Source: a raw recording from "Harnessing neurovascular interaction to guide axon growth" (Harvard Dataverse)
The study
The authors grow microvessels from human brain endothelial cells (hCMEC/D3, unlabelled) and GFP-labelled human brain vascular pericytes in a collagen/hyaluronan hydrogel inside a microfluidic device, as part of work on vessels and axons for spinal cord repair. No neurons or axons are described in this assay.

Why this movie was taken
It is one of many recordings in a barrier assay, made at several stage positions per device, with or without thrombin, a barrier-disrupting control. This gel is read from the file name as grown without flow, with no thrombin named; day 5 per the paper. 4-kDa FITC-dextran is perfused through the gel, outside the vessels, at 1 µL/min. GFP and dextran share one grey 488 nm channel: GFP cells are bright, dextran is diffuse, and anything excluding dye would look dark. Single confocal plane, 61 frames, 60 s apart, 0 to 60 min; 0.82 µm/pixel, about 630 µm across. Time 0 is frame 1; perfusion onset is unrecorded. Contrast is fixed (gamma 0.7). Frames are not registered, so drift can move cells or take them out of the plane. An abrupt view change at frame 57 is an artefact (inferred sample or focus shift). The field need not contain a lumen.

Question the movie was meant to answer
How does fluorescence inside any vessel lumen compare with that in the surrounding gel over time during dextran perfusion without thrombin?

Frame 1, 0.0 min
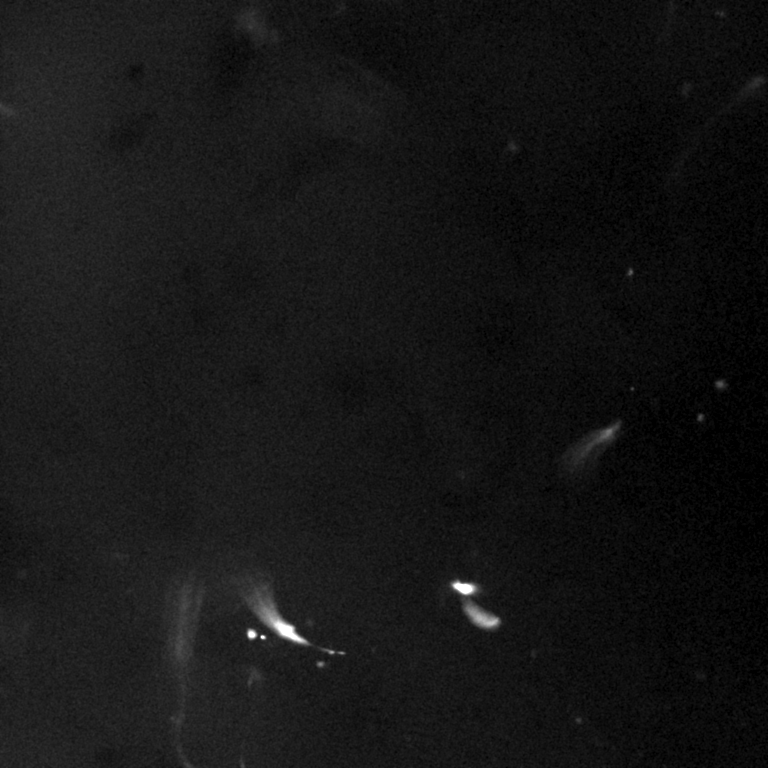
Human brain endothelial cells here have had five days in a collagen/hyaluronan gel to assemble into tubes, alongside GFP-labelled pericytes that in brain capillaries wrap the endothelium and help stabilise its junctions. A tight endothelium seals its cell-cell borders with claudin- and occludin-based junctions, so a small tracer such as 4-kDa dextran should cross only slowly. This cell line is a middling case: hCMEC/D3 monolayers make only moderately restrictive barriers, probably because claudin-5 is low (PMC7449095). Because the dextran is delivered from the gel side, the test runs inward: a sealed lumen should stay darker than gel filling with dye, while a leaky one should catch up. Without thrombin, nothing is deliberately contracting the cells or opening their junctions.

At this first time point the gel carries little tracer, with a weak diffuse signal clearly stronger on the left, perhaps an early dextran gradient, haze or uneven illumination. The pericytes are sparse and mostly spindle-shaped; one extends a thin, beaded process from a bright body, and others fade as they leave the focal plane, as expected of cells spread through a 3D matrix. A much dimmer GFP-positive cell with a thin process lies below the beaded pericyte. The small round bodies may be rounded cells or debris. A few cell-sized patches are already slightly darker than the gel, but no wall-bounded lumen stands out; with so little dye, even a tight vessel would have almost no contrast yet.

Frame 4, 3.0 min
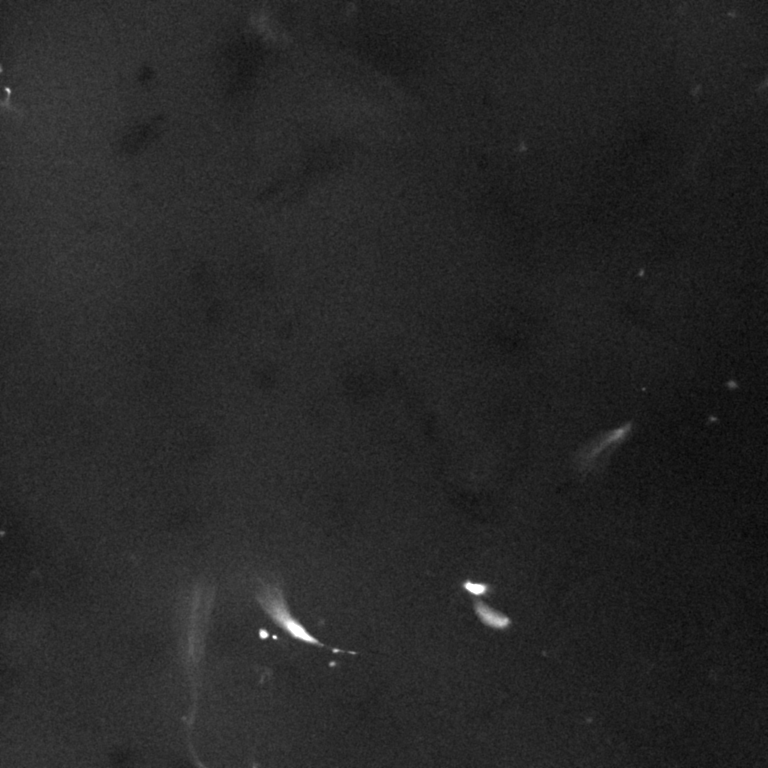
The gel is starting to fill with 4-kDa dextran, and the filling is speeding up: the diffuse signal creeps up for two minutes, then rises faster in the third. The left stays brighter, but it gains only slightly more than the right, so most of that slope was there before the main load arrived and may be earlier tracer, haze or uneven illumination. Near-even loading suggests that dye reaches this whole depth at nearly the same time rather than as a front crossing the field. So small a dextran probably diffuses a couple of hundred micrometres through a loose hydrogel in three minutes, which would also blur any front.

As the gel brightens, patches that take up less dye gain contrast. Several were already faintly present at the start, including elongated ones roughly 20-50 µm long in the upper left, and a faint dark curved track now shows near the centre. They could be unlabelled endothelial cells, short stretches of dye-excluding vessel, or denser gel; none yet has a continuous wall enclosing a lumen, so barrier tightness cannot be judged.

The pericytes keep their shapes and processes; their common shift is stage or gel drift, not migration.

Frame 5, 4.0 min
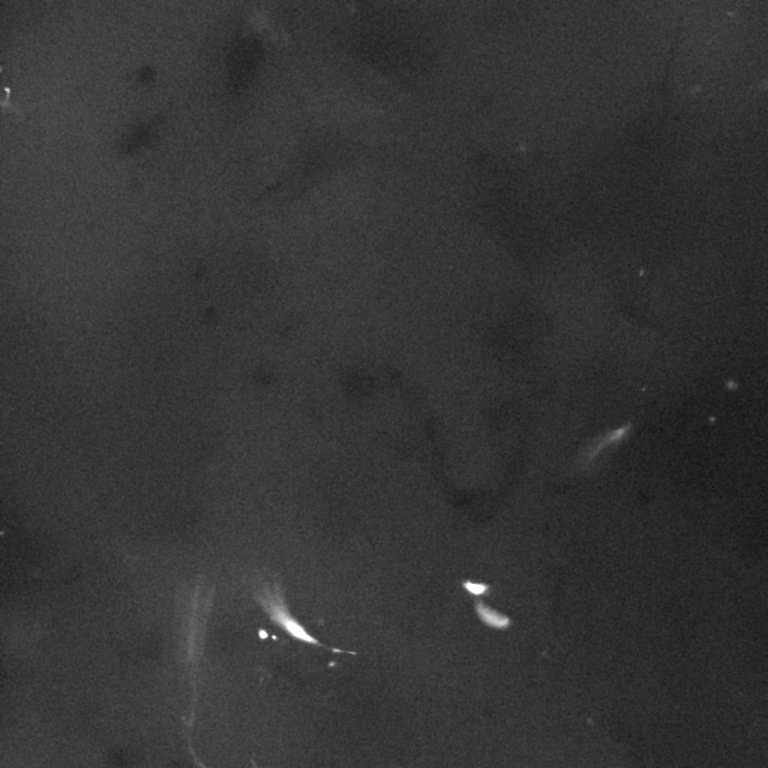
Dextran keeps loading the gel: the diffuse signal steps up across the whole field within this minute, including the dimmer right side. Tracer delivery is therefore still outpacing any equilibration, and the left-to-right slope persists.

Against this brighter gel, the central dark track now reads as a U, its second arm rising on the right. The band is roughly 10-20 µm wide and the loop about 75 µm across, a size that would fit a curving cord or narrow tube of unlabelled endothelial cells excluding dye. The space inside the U is about as bright as the gel outside. It is probably just gel, but if the band were the cut wall of a wider vessel, its interior would already hold tracer. The open top leaves this undecided, so barrier tightness still cannot be read.

The patches in the upper left also stand out more, partly perhaps through a small focus change. The pericytes show no clear contraction or retraction.

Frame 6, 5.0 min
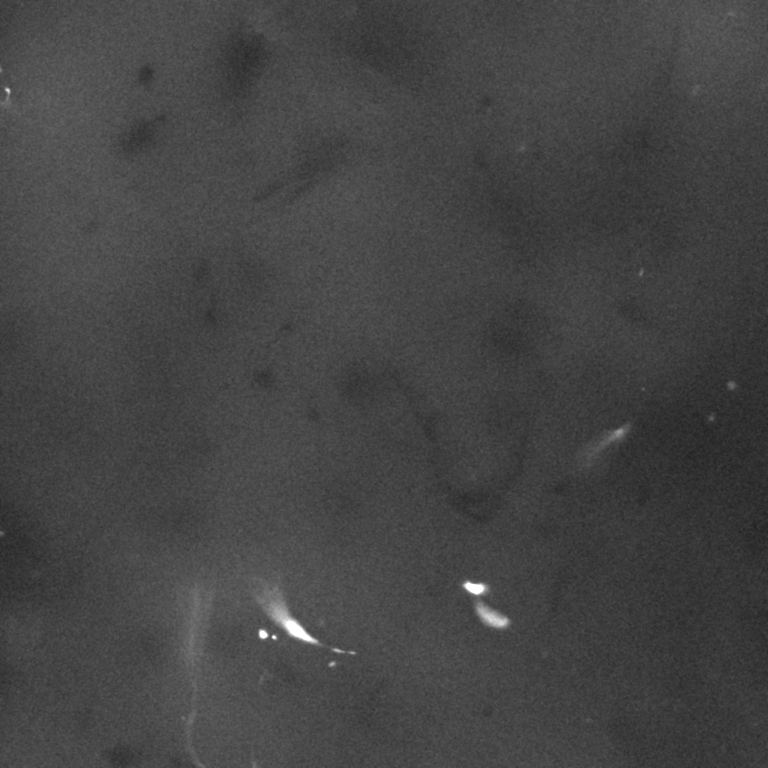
Dextran is entering the gel at its fastest so far: the diffuse signal rises by roughly two fifths in this minute, by almost the same amount from side to side. The brighter left is therefore a standing offset rather than a sign that dye is still sweeping across. The brighter gel now shows up more small dark spots, many about 10 µm across, the size of single cell bodies. They are probably unlabelled endothelial cells whose intact membranes keep dextran out of the cytoplasm, although a slight focus change could also have sharpened them.

In the upper left, one elongated patch now resolves into two roughly parallel dark strands with gel-like brightness between them. They could be two stretched endothelial cells, or the walls of a narrow tube whose interior already holds dye. The central U keeps its shape, and the space inside it brightens along with the gel outside, as expected of open gel or of a freely permeable space. Neither structure is visibly closed, so barrier tightness remains unread.

The pericytes hold their shape, with no visible contraction or process retraction.

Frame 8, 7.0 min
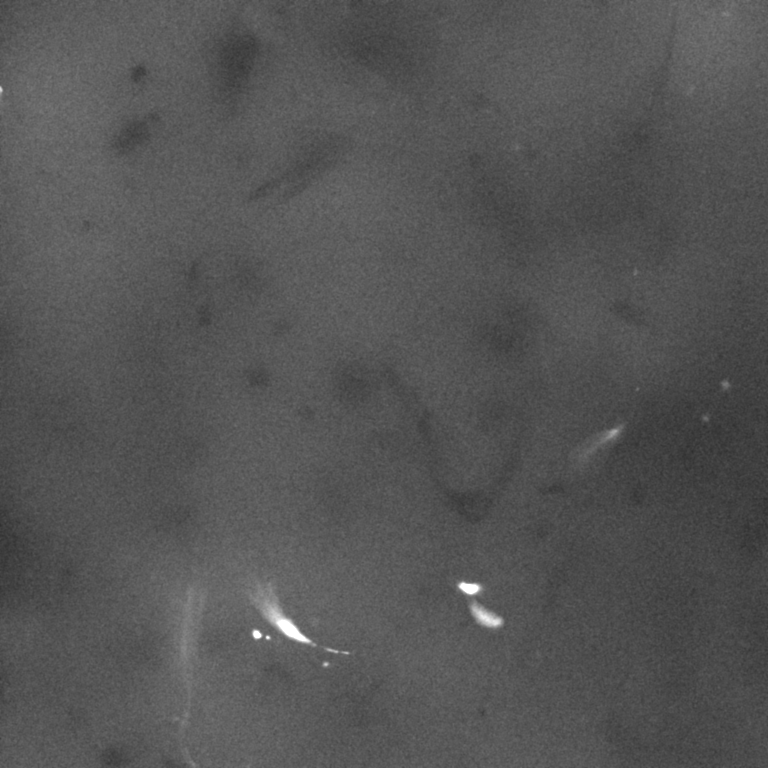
Dextran keeps loading the gel, which brightens at both 6 and 7 minutes by nearly equal amounts across the field, so tracer supply has not levelled off. The dark structures persist and fall further behind the gel. A 4-kDa dextran is only about 3 nm across, far smaller than typical collagen gel pores, so merely denser matrix should not exclude it strongly. That favours membrane-bound cells, although shadows from cells above the plane could contribute.

The cells need not all be endothelial. The dim GFP-positive cell below the beaded pericyte loses its contrast as the gel around it catches up, and a dark outline is emerging beside it. A pericyte with little GFP would do this: bright against empty gel, then dark once the gel outshines it. A small focus change could add to the effect.

The central U's left arm runs into the dark patch at its upper end, as a continuous multicellular cord might, but its interior still brightens with the gel. The paired strands in the upper left keep a brighter gap between them. A thin dark line at the upper right, perhaps a cell process or a gel crease, is clearer.

The pericytes share the leftward drift without contracting, and no enclosed lumen is resolved.

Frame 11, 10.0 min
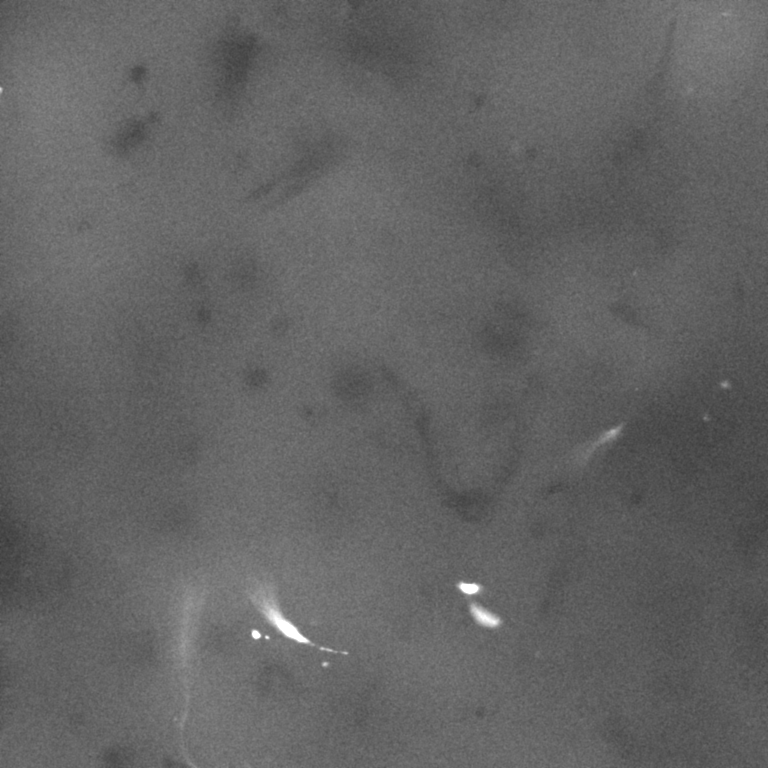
Dextran is still accumulating in the gel, which brightens through 8, 9 and 10 minutes. The pattern is patchy: the lower left edge stays dim while the upper right corner is bright. Because the whole field gains signal at much the same pace, uneven illumination or shadowing cells probably account for more of this pattern than a supply gradient does.

The dark bodies brighten in proportion to the gel and stay at a nearly fixed fraction of it, about 70-80% for the clearest. Out-of-focus dye above and below a cell would give such a fixed fraction, whereas dye seeping into the cytoplasm should make the cells catch up. This fits living cells whose membranes still exclude dextran.

The dim GFP-positive cell below the beaded pericyte has now turned slightly darker than the gel, so at least one presumed pericyte is probably joining the dark bodies.

The U and the upper-left pair of strands hold their shape, with no sign of endothelial remodelling. The U's interior still brightens with the gel, and with no closed wall it cannot report barrier tightness. The pericytes show no clear contraction or retraction.

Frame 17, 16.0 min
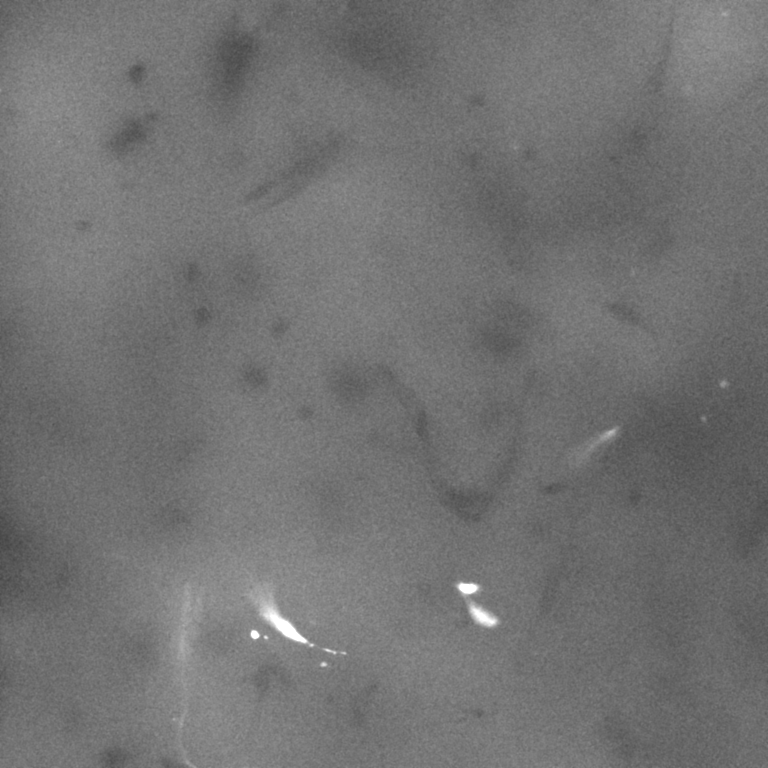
Dextran is still entering the gel, but more slowly: the diffuse signal rises by about a fifth over these six minutes, where earlier it rose by more than that within single minutes. The gel is moving toward a balance between perfused supply and spread of tracer but has not reached it. Bright and dim regions keep their places, which fits fixed shading or uneven illumination better than a moving dye front.

The presumed cell bodies stay at the same fraction of gel brightness, so the longer exposure has not visibly filled them. The compact dark swelling on the U's left arm and its thicker base could be cell bodies within a multicellular cord; a faint side strand on the left arm would fit a branch. The space inside still matches the gel outside, and no closed wall appears, so barrier tightness remains unread.

The dim GFP-positive cell below the beaded pericyte is now plainly darker than the gel, with spread arms. The larger pericytes hold their shape, including the beaded process. The lower-left GFP-positive process slowly sharpens while a tiny speck beside the small round GFP-positive body dims, more likely a gradual focus drift than new outgrowth.

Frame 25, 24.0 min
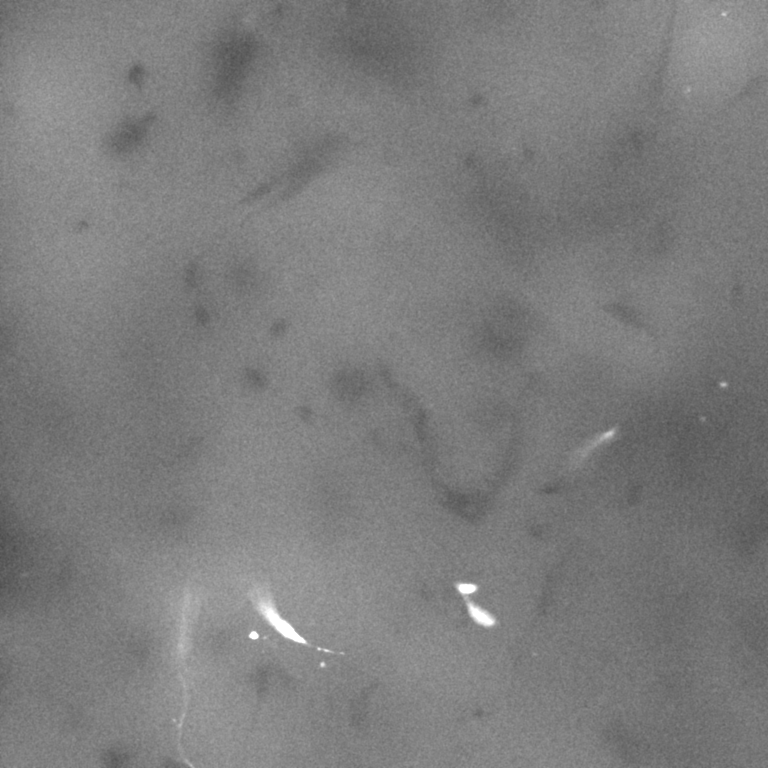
Dextran is still loading the gel, at about half the previous rate: the signal gains a further eighth over these eight minutes, so perfused supply still exceeds what spreads away. The fixed pattern of brighter and dimmer regions persists, as shading would predict.

The presumed cell bodies still stand out as darker than the gel after more than 20 minutes and have not caught up appreciably, which fits intact membranes with little uptake. The U keeps its outline, as do the paired strands and the small dark body at the upper left, so there is no sign of endothelial remodelling on this timescale. The dim GFP-positive cell below the beaded pericyte deepens further into a dark, branched silhouette, supporting the idea that pericytes as well as endothelial cells contribute dark bodies.

The pericytes do not contract. The tiny speck beside the small round GFP-positive body has nearly faded and the far end of the beaded process is dimmer, both probably a slow focus drift. The space inside the U still matches the outside gel; without a closed wall, this is not evidence of leak.

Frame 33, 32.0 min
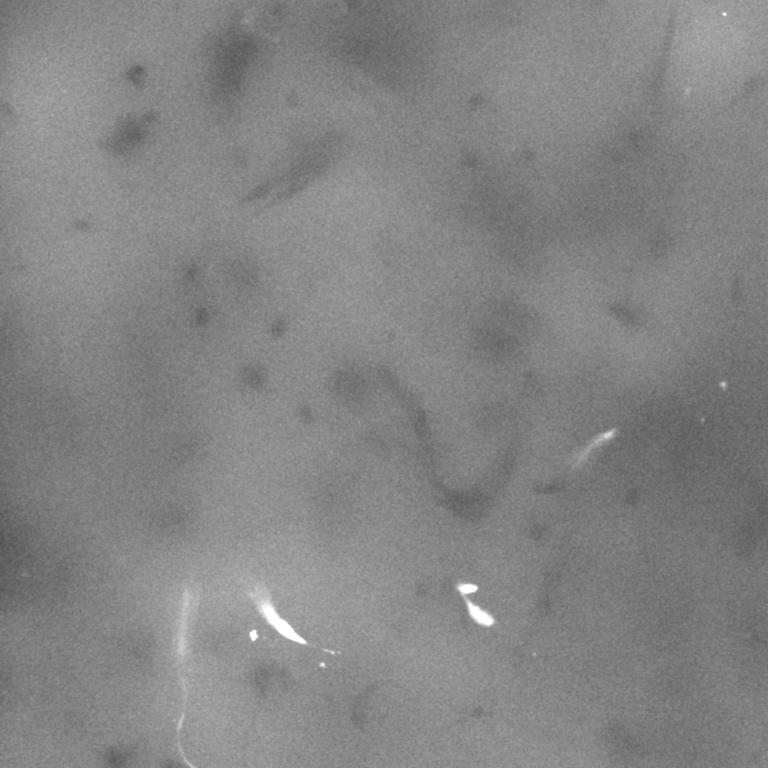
Dextran is still slowly loading the gel: the diffuse signal gains nearly another tenth over these eight minutes, at a steady pace, so supply still slightly exceeds spread through the matrix. The presumed cell bodies remain darker than the gel, still without clear filling.

The clearest change is in the small GFP-positive body beside the beaded pericyte, only about 8 µm across. It is compact and round until about 27 minutes, then pushes out a blunt lobe that lasts about three minutes and becomes several-lobed by 31-32, while the neighbouring pericyte body hardly alters. Focus alone explains that poorly, so it is probably a rounded cell or a membrane-bound fragment that is blebbing or deforming, which makes inert debris less likely. Death cannot be inferred from shape alone.

The U and the paired strands keep their shape, so the endothelial structures are not visibly remodelling. The larger pericytes show no clear contraction. The U remains open, with gel-like brightness inside, so the barrier question is still unanswered.

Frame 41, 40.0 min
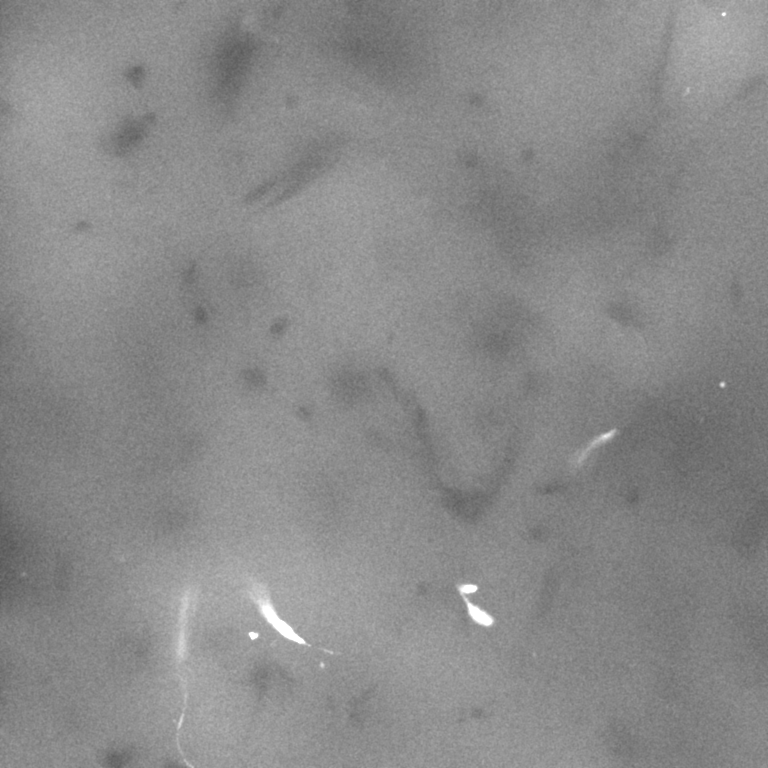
Dextran is still creeping up in the gel: the diffuse signal gains about 7% over these eight minutes, so supply and spread are approaching balance but have not quite met. Bright and dim regions stay in place. The presumed cell bodies remain at a nearly fixed fraction of the gel's brightness, so their membranes probably still exclude most of the tracer.

The small GFP-positive body beside the beaded pericyte keeps deforming. It is lobed at 32 minutes, more compact by 35, sends out a projection at 36-37, then is compact again at 38-39. Repeated change without lasting spread or travel fits blebbing, in which pressure pushes membrane out over some 10-30 seconds and a rebuilt, contracting cortex pulls it back over one to two minutes (PMC4632591). Frames a minute apart cannot follow single blebs. Tumbling of an irregular fragment is an alternative. Its retained GFP argues against gross membrane rupture, though saturation would hide partial loss.

The larger pericytes do not contract. The beads of the thin process dim together with a separate GFP-positive speck just below it, which favours a slow focus drift over retraction. The U is unchanged, and no closed lumen offers a barrier reading.

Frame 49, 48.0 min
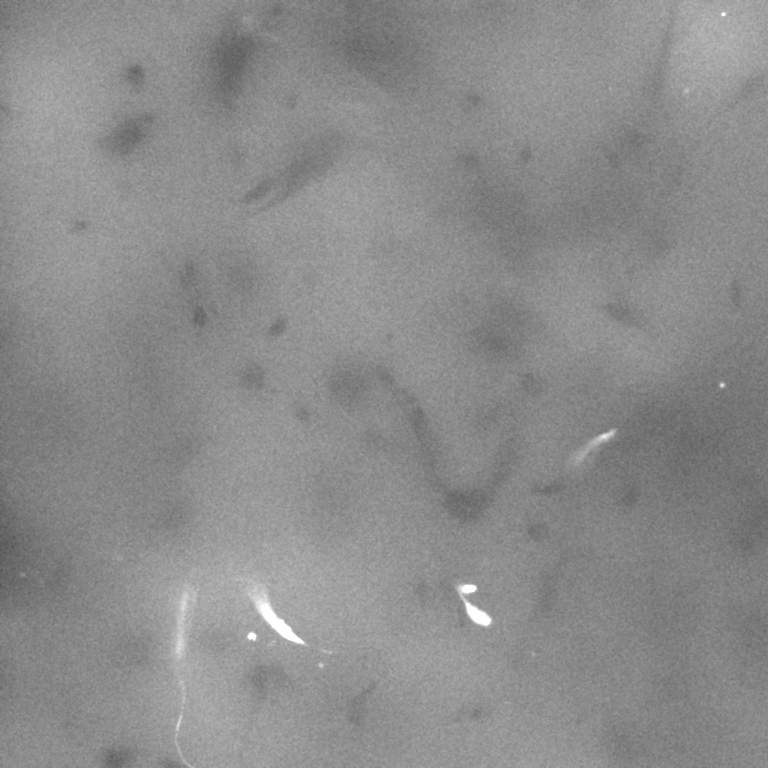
Dextran in the gel now reaches its plateau: the signal stops rising at about 42 minutes and then stays within about 1%, so supply and spread are balanced, although bleaching could offset a small continuing influx. The presumed cell bodies and the U-shaped band remain darker than the gel, with no visible filling. In the band, that fits a solid cord of dye-excluding cells, but a narrow tube with a sealed lumen could look equally dark. Because wall and lumen cannot be told apart, persistent darkness here is not yet evidence of a tight barrier.

The small GFP-positive body beside the beaded pericyte still deforms in place: multi-lobed at 41-45 minutes, more compact by 46-47, and slightly lobed again at 48. Blebbing remains plausible, as does a tumbling fragment, and its GFP is retained.

The larger pericytes hold their shape, and the GFP-positive bridge between the paired bodies persists. The beaded process stays faint, and its outermost beads are now barely above background. A focus drift remains the likelier cause, but retraction of its tip cannot be excluded.

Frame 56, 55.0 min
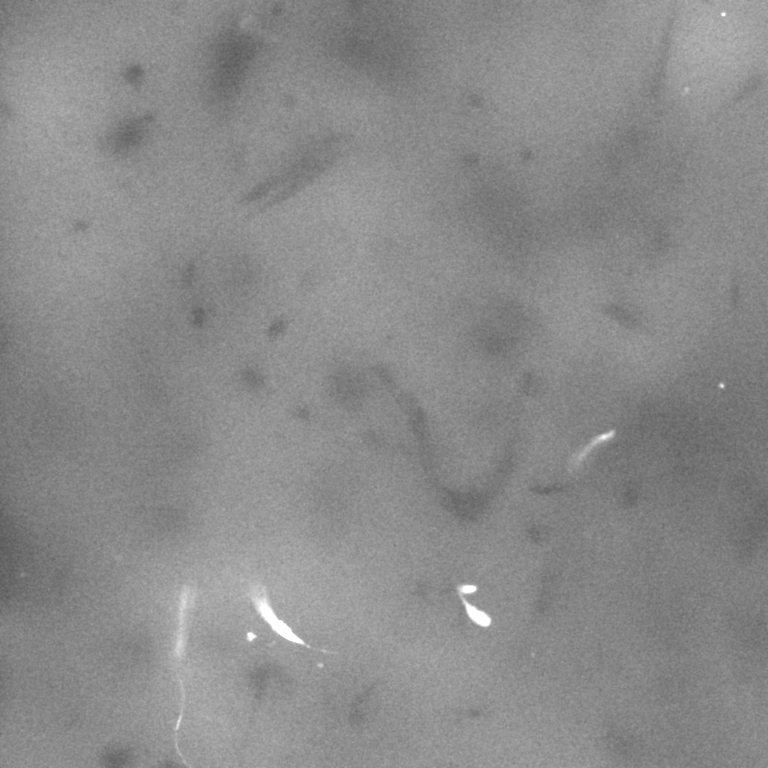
Dextran in the gel stays at its plateau, changing by only about 1% over these seven minutes, so supply and spread remain balanced. The presumed cell bodies are still darker than the gel, with no visible filling late in the hour.

The U-shaped band is unchanged. The faint strand meeting its left arm has kept the same contrast since the gel first filled, which fits a standing side branch of a cell cord and rules out calling it a new sprout. A dark cell-sized body lies beyond the right arm's upper end and has grown slowly clearer, probably with focus, but no measurable dark link joins the two. No wall closes around a lumen, so barrier tightness remains unread.

The beaded pericyte's process brightens slightly where it leaves the body at 54-55 minutes, but its outer beads stay dim, so focus drift is still the likelier reading and tip retraction is not excluded. The larger pericytes do not contract. The small GFP-positive body beside it rounds up by about 53 minutes, then turns angular and lobed again at 54-55, still in place and bright, so blebbing and tumbling both remain possible.

